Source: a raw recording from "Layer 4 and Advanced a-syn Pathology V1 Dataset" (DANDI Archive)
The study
Alpha-synuclein preformed fibrils (PFFs), which seed Lewy-like aggregates, were injected into mouse primary visual cortex (V1), and neuronal calcium was imaged there in vivo in layer 4 (3-6 months after injection) and, in other mice, at an advanced stage of pathology.

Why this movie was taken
It is one of many recordings collected to follow neuronal activity after injection, and was not chosen for what it shows. It is a spontaneous activity run in a live Scnn1a-Cre:GCaMP8s mouse at 4 months; the file does not say whether this mouse got fibrils or was a control. Two-photon imaging of GCaMP8s, targeted mainly to layer 4 excitatory neurons; it brightens when they fire and does not label aggregates. Left: fluorescence, fixed contrast. Right: same field, dF/F above each pixel's 30th percentile in this clip, 0% black to +91% white; fine speckle is noise, embossed edges are tissue motion. Imaged at 10 Hz; 4 raw frames averaged per frame (about 0.4 s), so faster events are blurred. The 59.6 s clip is 600 of 3000 raw frames, rigidly aligned, downsized and smoothed. No bleaching correction; scale not recorded; orientation uncertain.

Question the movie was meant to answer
What spontaneous calcium activity, if any, do the labelled V1 neurons show over this minute, where in the field, and how is it arranged in time across cells?

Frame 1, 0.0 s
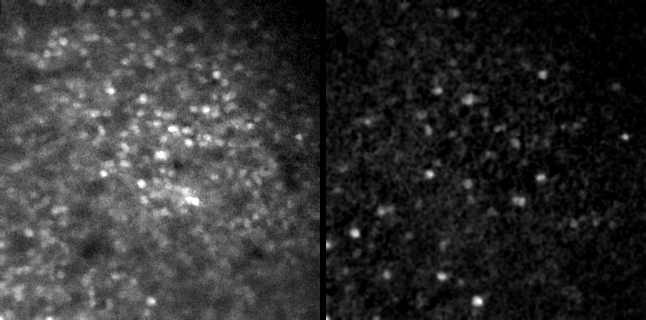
The cells here are mainly layer 4 excitatory neurons of mouse V1, the layer where visual input from the thalamus arrives; they also excite one another and pass activity to other layers. When one fires, calcium enters through voltage-gated channels and binds GCaMP8s, so its soma brightens and then fades as calcium is pumped out. With no stimulus programmed, firing should reflect ongoing thalamic and cortical drive, which in other work varies with arousal and movement. The recording probes how this activity is distributed among cells. In other studies, seeded alpha-synuclein aggregates can disturb synapses and excitability, but this mouse's treatment is unknown and aggregates are unlabelled.

At the start, the network is sparsely active. Roughly fifteen to twenty scattered somata stand clearly above their own low-calcium level, while most labelled neurons stay near theirs. Active cells lie both within the dense central population and beyond it, mostly singly, with a few close pairs. Many of the central somata with the brightest raw fluorescence show little dF/F, so their brightness probably reflects indicator content or resting calcium more than current firing. The dark gaps between cells are probably blood vessels. One frame cannot tell whether the active cells fired together or are at different stages of separate transients.

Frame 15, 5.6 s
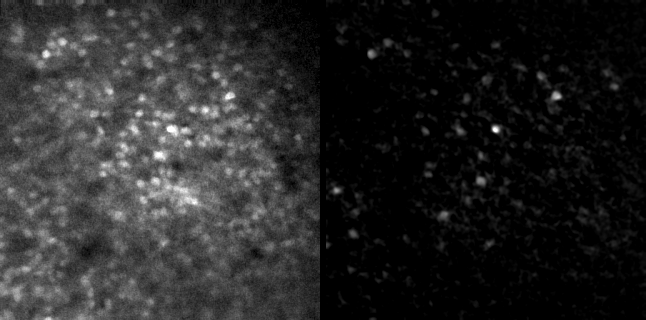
Activity thins while passing from one set of neurons to another, instead of the layer rising and falling together. The number of clearly active cells falls from about 25 to about 13 over these seconds. Several cells active at the start, including those near the field's lower edge, lose their calcium signal over about 2–4 s, while a few others take over. A central soma that already had bright raw fluorescence switches on by 3.6 s and is still rising to 5.6 s. A cell beside the dense population flares at 5.2 s and is already falling at 5.6 s, when one in the far cluster is also lit.

The staggered onsets and decays argue against a single shared volley. Even in a close pair, one soma fades while its neighbour remains bright at 2.0 s, suggesting that nearby cells receive or integrate their inputs differently. Because GCaMP8s decays within a fraction of a second after single spikes in other work, signals lasting seconds probably reflect repeated firing. The darker dF/F background at 5.6 s is not clear evidence of network silencing, since it fluctuates between frames and coincides with motion-like texture.

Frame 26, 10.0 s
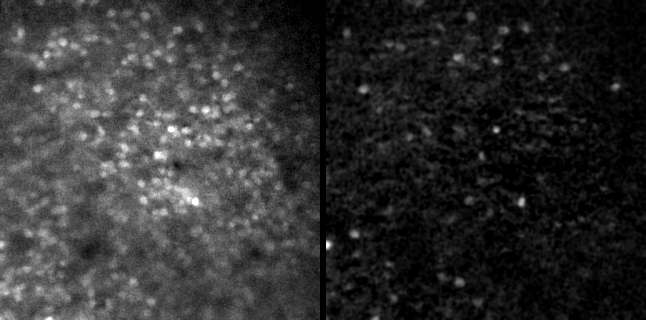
The network falls to a brief low in activity and then rebuilds, with each cell holding its calcium for a different time. Clearly active cells drop to about six at 6.4 s and recover to about 17 by 8.0 s. The central soma that switched on by 3.6 s is one of the few to persist; it dips at 6.8 s, recovers by 7.2–7.6 s, then declines gradually and is still above its low level at 10.0 s. More than 6 s of signal far outlasts one GCaMP8s transient, so this neuron is probably firing repeatedly at a falling rate.

A nearby soma rises from 6.4 s, is strongest around 7–8 s, then weakens. Another, at the lower edge of the dense population, returns by 8.0 s after fading earlier and peaks near 9.2 s. Their peaks come in succession, but three cells on one occasion cannot show that one drives the next. Meanwhile the active far-cluster cell and the one beside the dense population fade by 6.4–7.2 s, and other outlying cells take over.

Fluorescence dips by about an eighth across the field at 6.0–6.4 s, vessel shadows included, and recovers by 8.0 s. Quieter neuropil could do this, but a dip this uniform could also be a change in overall image brightness; correcting for it still leaves fewer somata active.

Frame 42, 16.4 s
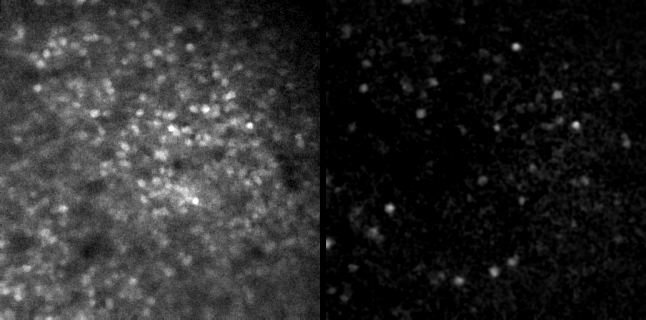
The network still passes activity between individual cells, but between about 13.6 and 14.8 s several switch on in close succession. Before that, a soma in the dense population flares at 10.4–11.2 s, sags, rises again at 12.8 s and clears by about 14.4 s, so it probably fires more than one burst. The lower-edge cell strengthens over the same moments and is brightest at 12.8–13.2 s, then declines. Two upper cells jump at 13.6–14.0 s, others follow by 14.4 s, and two become the strongest at 14.8–15.2 s. This loose grouping could reflect shared thalamic or cortical input, although chance or a slight focus change could also produce it.

Neighbours still act separately: one soma is active at 11.2–12.0 s, and one right beside it at 14.4–15.2 s. Near the lower margin, three cells are bright together at 16.4 s with different histories: one had faded and returned, one began by 14.4 s, and the third rose last. Individual cells can therefore be recruited again within seconds.

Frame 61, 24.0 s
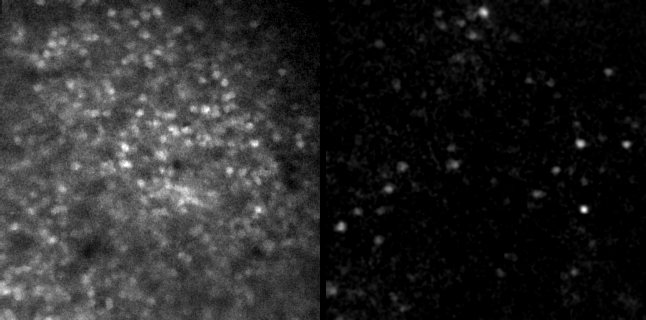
The network now recruits cells more strongly and more nearly together than at 14.4 s. About thirty somata are clearly active at 19.2–20.0 s, up from about 18 at 16.4–17.2 s, spread through the dense population, the top and far sides of the field, and the outlying lower region. Many climb over 1–3 s rather than in one step. Between 18.8 and 20.0 s the background darkens while most of these cells stay bright, so a general rise in neuropil signal or a focus shift is a poor explanation. A shared thalamic or cortical drive, perhaps linked to arousal, is plausible, but neither is measured here.

The drive does not lock the cells together. In one close pair, one soma is already strong at 17.6 s and near maximal to 19.2 s, while its neighbour climbs until 19.2–19.6 s; both then decline and are nearly back to their low level by 24.0 s. Another dense-population cell peaks at 20.0–20.8 s and fades unevenly over about 3–4 s. A cell at that population's margin weakens at 21.6 s and then brightens again to 24.0 s, probably because it resumed firing as the wider episode subsided.

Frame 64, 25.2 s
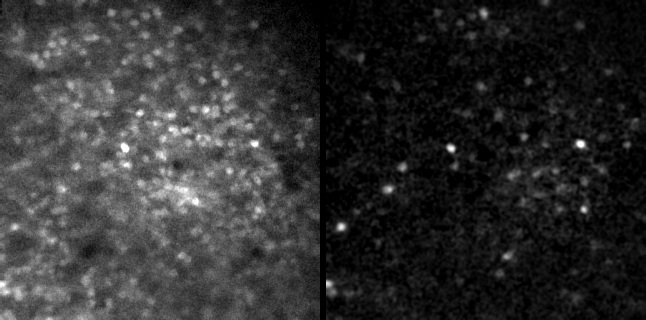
The network recruits another scattered set of neurons within about a second, as some cells from the preceding episode quiet. A soma at the edge of the dense population climbs from faint at 24.0 s to strong at 24.8 s and holds to 25.2 s, while the one just beside it stays weak. GCaMP8s itself rises within milliseconds in other work (PMC10060165), so the climb over successive frames probably reflects a burst of spikes adding calcium. A cell on the population's opposite side also strengthens and stays high, as do two outlying cells, whereas the margin cell that had resumed firing declines, as does one near the top of the field.

The number of clearly active cells rises from about 15 to about 25 over this second, so these near-coincident rises could share an input, though one occasion is weak evidence. From 24.8 s, the lower dense population also brightens faintly and diffusely along with the wider background. Neuropil or weak firing could explain this, but so could a slight focus shift.

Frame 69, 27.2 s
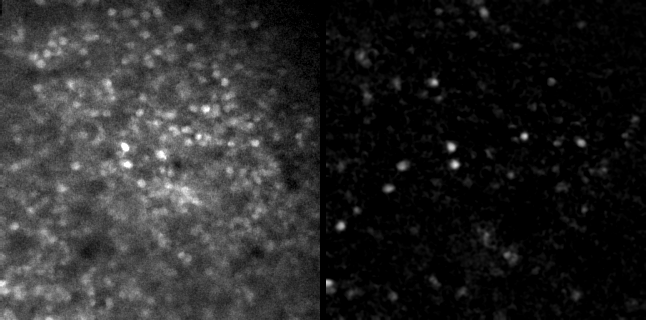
Neighbouring neurons now overlap in activity, but they start at different times. The soma at the edge of the dense population that peaked around 25.2 s dims slightly, then stays clearly raised to 27.2 s, so it is probably still firing. The cell just beside it is faint until 25.6 s, switches on by 26.0 s and becomes the stronger of the two by 26.8 s. The delay could mean that one excites the other, but a shared input integrated at different rates, or separate inputs, would look the same.

Two more cells join: one above the dense population from 26.0 s and one within it from 26.4 s. Meanwhile the strong cell on the opposite side declines over about 2 s, as does one below it, consistent with firing slowing or stopping and calcium being cleared. Two outlying cells weaken more slowly. The diffuse brightening of the lower dense population largely fades while these somata stay active, so it does not track their activity.

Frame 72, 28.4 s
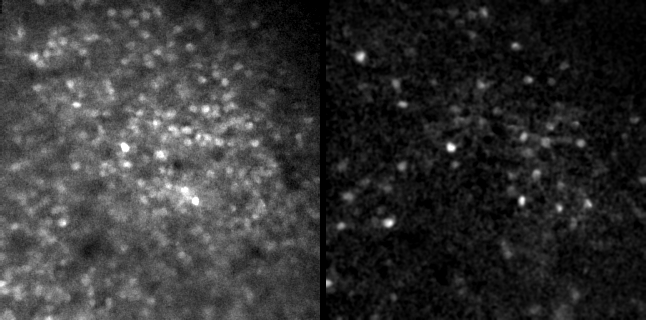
The network recruits a new, broader group of cells, especially in the lower dense population, as part of the earlier set quiets. One soma there is silent at 27.6 s, faint at 28.0 s and strong at 28.4 s; several weaker cells around it and an outlying cell brighten at that last step. Such steep rises suggest short bursts of spikes. A far-cluster soma started earlier, climbing from 27.6 s and holding, so recruitment is again staggered.

The close pair now diverges: one soma strengthens again while its neighbour falls to about half its 27.2 s signal by 28.4 s. Their overlap was therefore temporary, and the first is probably still firing as the other clears its calcium.

Background dF/F dips at 27.6 s and rises widely by 28.4 s. Shared input recruiting both somata and neuropil would fit, but a slight focus shift could contribute, particularly to the faintest new cells; the strongest rises far exceed the background change.

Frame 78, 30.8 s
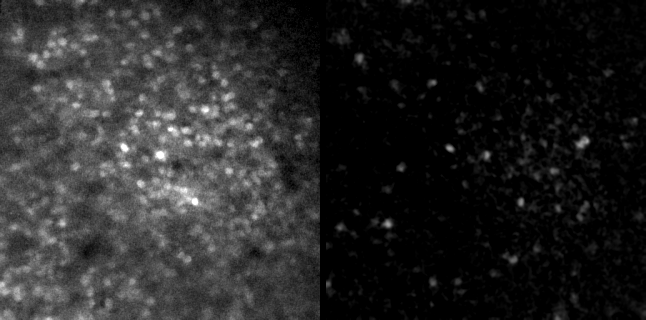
The broad group recruited at 28.4 s now quiets, mostly over about 2 s, while only a few new cells take over. Recruitment peaks at 28.4–28.8 s, when several cells on the far side of the dense population strengthen, then most weaken step by step. The strong lower-population soma, the edge soma, the outlying cell and the far-cluster cell fade more slowly and remain raised at 30.8 s. Such slow decays suggest that firing tapers off, rather than stopping at once.

Meanwhile, a central soma with bright raw fluorescence rises from 29.2 s and holds, and an outlying cell above the population climbs at about the same time. At the population's far margin, one soma has been active since 28.4 s and its immediate neighbour joins only at 30.4 s, another staggered pair.

At 30.8 s the background drops sharply, most of all away from the dense population. Reduced neuropil activity could do this, but so could a focus shift, so part of the last dimming may not be neuronal.

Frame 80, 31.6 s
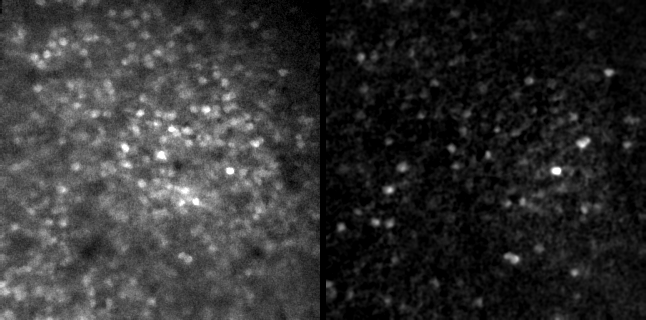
The network starts a new round of scattered recruitment, led by one soma in the dense population that goes from faint at 30.8 s to clearly active at 31.2 s and the strongest in the field at 31.6 s. That climb probably reflects a burst of spikes whose calcium adds up. An outlying cell beyond the population's upper far side rises over the same two steps, and another outside its opposite side brightens too, so distant cells share this onset, perhaps by common input or by chance.

Two close pairs below and to the side of the population become jointly active as their weaker members rise, while both far-margin neighbours stay raised, so nearby cells can overlap for a second or so after staggered starts.

The background recovers by 31.6 s and may lift the faintest cells. The edge soma and the bright central soma only hold level as it rises, at less than half the leader's signal, so they are not part of this onset.

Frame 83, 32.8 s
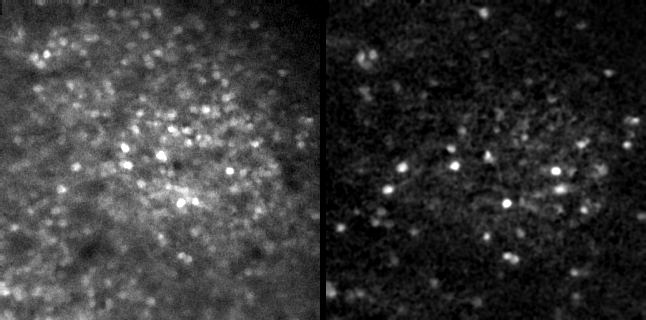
The round that began at 31.2 s now builds into a broad episode, from about 27 to about 40 clearly active cells, because new cells join while its leader stays near maximal. A lower-population soma goes from faint at 31.6 s to very bright by 32.4 s, and a cell just below the leader rises over the same steps. A soma on the population's opposite side stays weak until 32.0 s, then jumps at 32.4 s as an outlying cell near it strengthens. Far-cluster somata also brighten, as does a cell at the field's top. Recruitment spread over about a second across such distances fits a shared drive that cells reach threshold for at different times, though local excitation could add to it.

The membership is not random: about 20 of the 22 cells active at 25.2 s are active again at 32.8 s, where about five would be expected by chance, so much of one group returns. Participation remains selective: the outlying upper far-side cell slips back while the far-margin soma holds level. In the close pair below the population, the stronger member switches. Motion-like streaks by 32.4 s make the central bright soma's small, elongated rise uncertain, but cannot explain the strong round somata.

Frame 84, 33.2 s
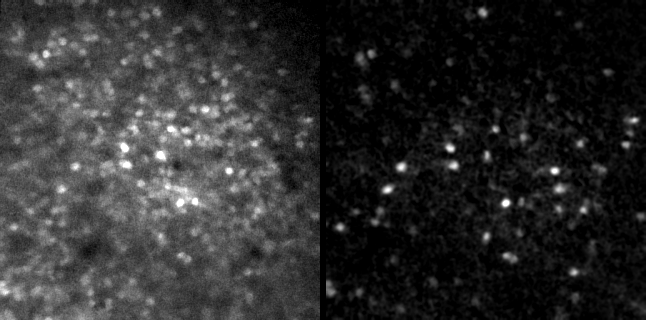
The broad episode passes its peak and begins to wane, with most participants dimming a little together while a few cells are still being added. The leader, the lower-population soma and two outlying cells on the opposite side stay strong, so they are probably still firing or have only just slowed. The cell below the leader, the far-cluster somata and the close pair below the population weaken.

On the population's opposite side, the soma that jumped at 32.4 s declines while its immediate neighbour, only moderately active at 32.8 s, becomes the stronger of the two. This is another staggered pair: neighbours reach their peaks at different times within the same episode. A small soma in the upper dense population also appears, against a darker background, so a general brightening cannot explain these rises.

That background drop, whether from less neuropil activity or a slight focus shift, may account for some of the shared dimming. One 0.4 s step cannot yet show that firing has stopped.

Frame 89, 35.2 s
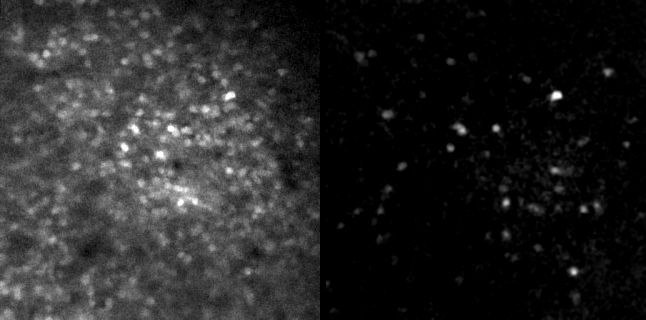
The broad episode ends over about 2 s, with cells dropping out at their own pace until about 20 remain clearly active. Most participants dim in small steps, including the two outlying cells on the opposite side, consistent with firing tapering as calcium clears. The lower-population soma stays strong until 34.4 s and then weakens. In the opposite-side pair, the earlier soma is weak by 34.4 s and quiet by 35.2 s while its neighbour is still bright at 34.4 s and fading by 35.2 s, so the stagger seen at their peaks carries into their decline.

A soma at the dense population's upper far edge starts late: it is faint at 34.0 s, clear at 34.4 s, strong at 34.8 s and the field's brightest at 35.2 s, probably firing a sustained burst. The small upper soma persists, and two touching cells near it stay raised.

The background darkens unevenly by 35.2 s; lower neuropil activity or a focus shift could exaggerate the fading, but not explain these rises.

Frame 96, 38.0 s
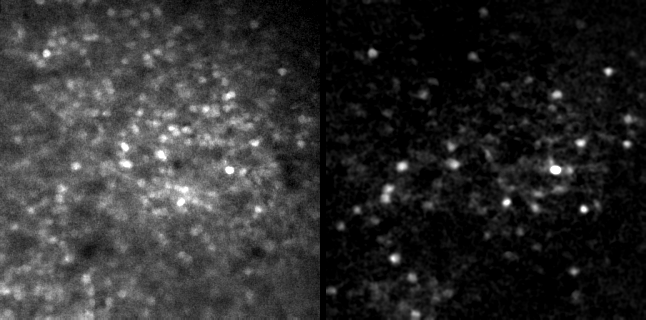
The network builds from about 20 active cells to about 35 in another broad, staggered episode. The upper far-edge soma stays near maximal until 37.6 s and then weakens at 38.0 s, about 3 s of probable repeated firing. An outlying cell on the same side climbs from 35.2 s, and a soma lower in the dense population, already moderately active then, climbs through 36.0 s and becomes the field's strongest by about 37.2 s. These gradual climbs suggest spikes adding calcium faster than it is cleared. The lower soma's neighbour brightens with it at 36.0 s but stays much weaker, so the two overlap without sharing the same drive.

Another far-side soma joins by 36.8 s, as the small upper soma and touching cells fade. By 37.6–38.0 s, recruitment extends to the population's opposite side, an outlying lower cell and the far cluster. Much of the far-side set also fired in the 18.8–20.0 s episode: about 15 of the 30 cells active then are active again, where about seven would be expected by chance. A recurring shared input or local coupling could reassemble them.

Diffuse brightening appears on the far side first, then more widely. Neuropil activity could spread this way, but so could uneven tissue motion; neither readily explains the strongest somata.

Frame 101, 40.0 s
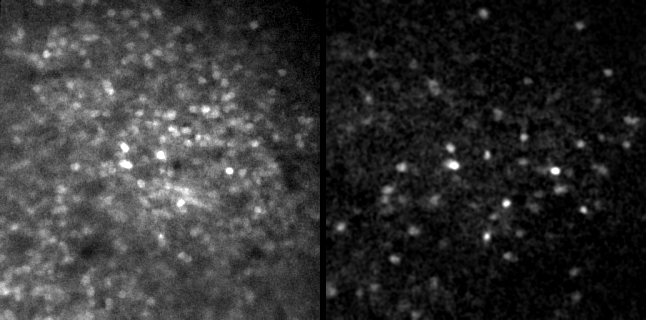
The broad episode persists by changing members rather than narrowing: about 35–40 cells stay clearly active throughout, as late recruits replace those that drop out. The field's strongest soma stays near maximal, and the bright lower-population soma holds throughout, so both are probably still firing repeatedly. The strongest soma's neighbour is raised at 38.4–38.8 s but nearly quiet by 40.0 s, again showing separate control of adjacent cells. The upper far-edge soma, several outlying cells and the far cluster fade over 1–2 s, consistent with slowing firing and calcium clearance.

On the population's opposite side, one member of a close pair strengthens at 38.8 s and stays high, while its partner rises less. A cell below the population climbs from faint at 38.0 s to strong at 40.0 s, and small cells appear late near the top of the field and within the population. The diffuse brightening largely recedes by 39.6 s while these somata persist, so it does not explain their signal. The central bright soma's narrow, elongated rise remains uncertain because slight motion could produce it.

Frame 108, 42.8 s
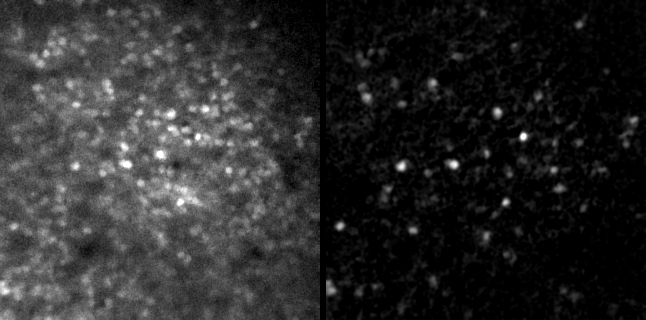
The network hands its activity from the far side of the dense population to cells within it and on its opposite side, without a new broad volley. The far-side soma that dominated the last episode holds until 40.8 s, drops clearly by 41.6 s and is faint by 42.8 s, so its firing probably slowed or stopped after several seconds. The small cell that had just appeared within the population brightens steeply by 40.8 s and stays strong, consistent with sustained firing. A cell just outside the opposite side and another in the upper population climb more slowly, over about 1.5–2.5 s, probably because spikes add calcium faster than it is cleared.

In the opposite-side pair, one soma stays strong while its partner fades by 41.6 s, again showing separate control of neighbours. The lower-population soma and the cell below it wane gradually. The background darkens at 42.4–42.8 s and may exaggerate the late fading, through less neuropil activity or a focus shift, but the newly active somata persist against it.

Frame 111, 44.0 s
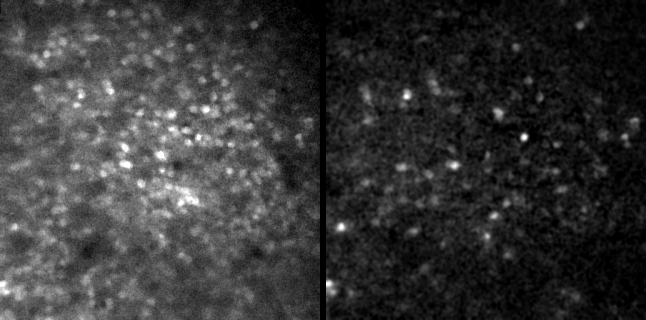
The network stays fairly active, at about thirty clearly active cells, while new neurons are recruited one at a time. The small soma within the dense population and the strong member of the opposite-side pair stay high and decline only slightly, so both are probably still firing repeatedly. The cell just outside that side fades steadily from 42.8 to 44.0 s, as expected if its firing slows and calcium is cleared.

New activity arises beside cells that were already raised. An outlying soma above the opposite side switches on at 43.6 s and is strong by 44.0 s, while the cell touching it stays faint. Near the population's lower edge, a soma climbs from 43.2 s as its brighter neighbour declines, another handover without evidence that one drives the other. An outlying cell at the field's margin also climbs over about a second.

The background lifts widely at 44.0 s. Neuropil activity or a focus shift could cause this and may explain the upper soma's partial recovery, but the new cells began rising earlier, against a dark background.

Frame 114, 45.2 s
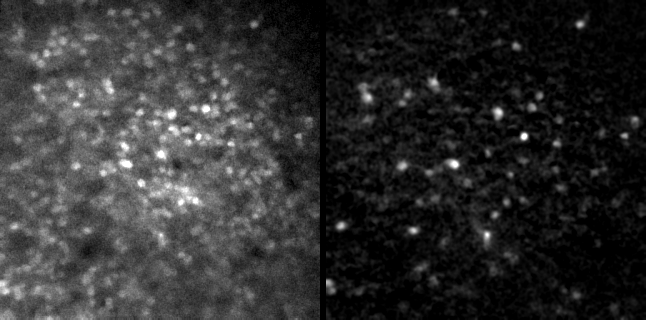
The network keeps about 35 cells active by trading members: several cells outside the dense population strengthen over about a second while recent recruits quiet. The outlying soma that was strong at 44.0 s falls in steps to about half by 45.2 s, which fits a short burst followed by calcium clearance. Two clusters on either side of it brighten meanwhile, as do a cell near the top of the field and one in the outlying lower region. Their distance apart makes a shared input possible, but the rises are gradual and unlocked.

At the population's lower edge the newly risen soma peaks at 44.4 s and then weakens, while the cell below it, which had been fading until 43.6 s, fires again and stays strong to 45.2 s. The short tail on this lower cell could be a proximal dendrite or an overlapping cell.

The small soma within the population stays near maximal, and the opposite-side soma remains high. The background falls from 44.8 s, yet the upper soma holds its recovery, so renewed firing now explains it better than the earlier background lift.

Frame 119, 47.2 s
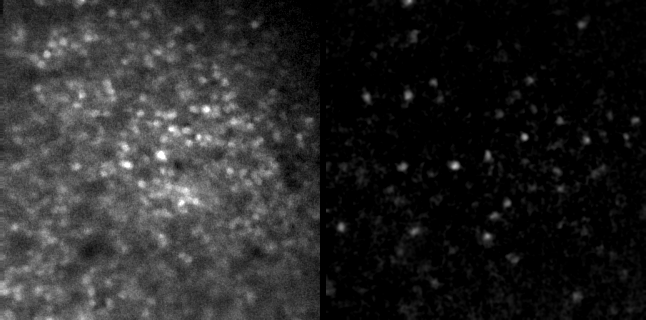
The network winds down here: several sustained neurons lose calcium gradually while only a few new ones join, so clearly active cells fall from about 35 to about 20. The small soma within the dense population stays strong to about 46.4 s, more than 5 s in all, and then dims with the field at 47.2 s while remaining well above its low level, so it has not clearly stopped firing. The upper soma, the lower-edge soma and the top-of-field cell also fade over 1–2 s, as expected if firing slows and calcium is cleared. The opposite-side soma lasts best and is the field's strongest at 47.2 s.

Recruitment continues cell by cell. An outlying soma strengthens from 46.0 s as the brighter cluster beyond it fades, and two far-side somata peak in turn, at 46.4 and 46.8 s. A cell at the field's top edge appears only at 47.2 s.

Background dF/F lifts at 46.4 s and drops sharply by 47.2 s. Less neuropil activity or a focus shift could exaggerate the last dimming. The central bright soma's narrow rise, dark-edged at 46.4 s, still looks partly motion-driven.

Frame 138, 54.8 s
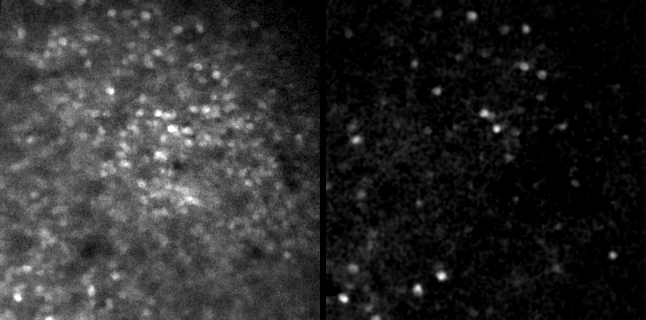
The network shifts its activity from the sustained cells of the last episode to a new set, mostly outside the dense population. The opposite-side soma fades by 49.6 s. The small soma within the dense population, which had dimmed at 47.2 s, recovers and outlasts it: it is strong at 48.4–49.2 s and nearly quiet only by 51.2 s, so it has held a raised signal for about 10 s. An outlying lower soma peaks at about 48.0–48.4 s and clears sooner.

The replacements arrive in stages and many persist. Three upper outlying cells are raised from 49.6–51.2 s to 54.8 s. In the outlying lower region, one soma holds from about 50.8 s, another strengthens from 51.6 s, and a neighbour of the first joins only at 54.8 s. A close pair in the dense population is also staggered: one soma is moderately active from about 50 s, the other from 53.6 s, and both are strong at 54.8 s.

Repeated firing fits these durations. However, a slow focus drift could change which cells are sampled, since the background also shifts unevenly; it explains the late, steep rises less well.

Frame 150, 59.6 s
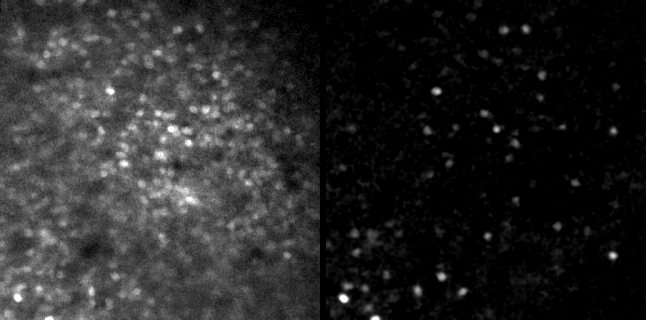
The network ends the minute by dropping part of its last set of active cells, keeping a few and adding a scattered late group. Near the top of the field, one soma weakens by 55.6 s and is near its low level by 58.8 s while two others there stay raised, one strengthening by 58.0 s. In the dense population's close pair, one soma weakens after 57.2 s while its partner holds to the end, so neighbours again separate. The brightest outlying lower soma remains near maximal throughout, probably through repeated firing, although the slow focus drift suspected earlier could contribute.

From 58.0 s an upper soma and one below the population climb together, strong by 58.4 s, and one on the far side jumps at 58.8 s. The background falls only from 58.8 s, but these cells stay bright against it and their rises far exceed its earlier lift, so they probably burst.

Over the minute, activity is sparse and distributed, with staggered handovers and occasional broader episodes that suggest partly shared input. Without a control comparison, none of this can be attributed to alpha-synuclein.

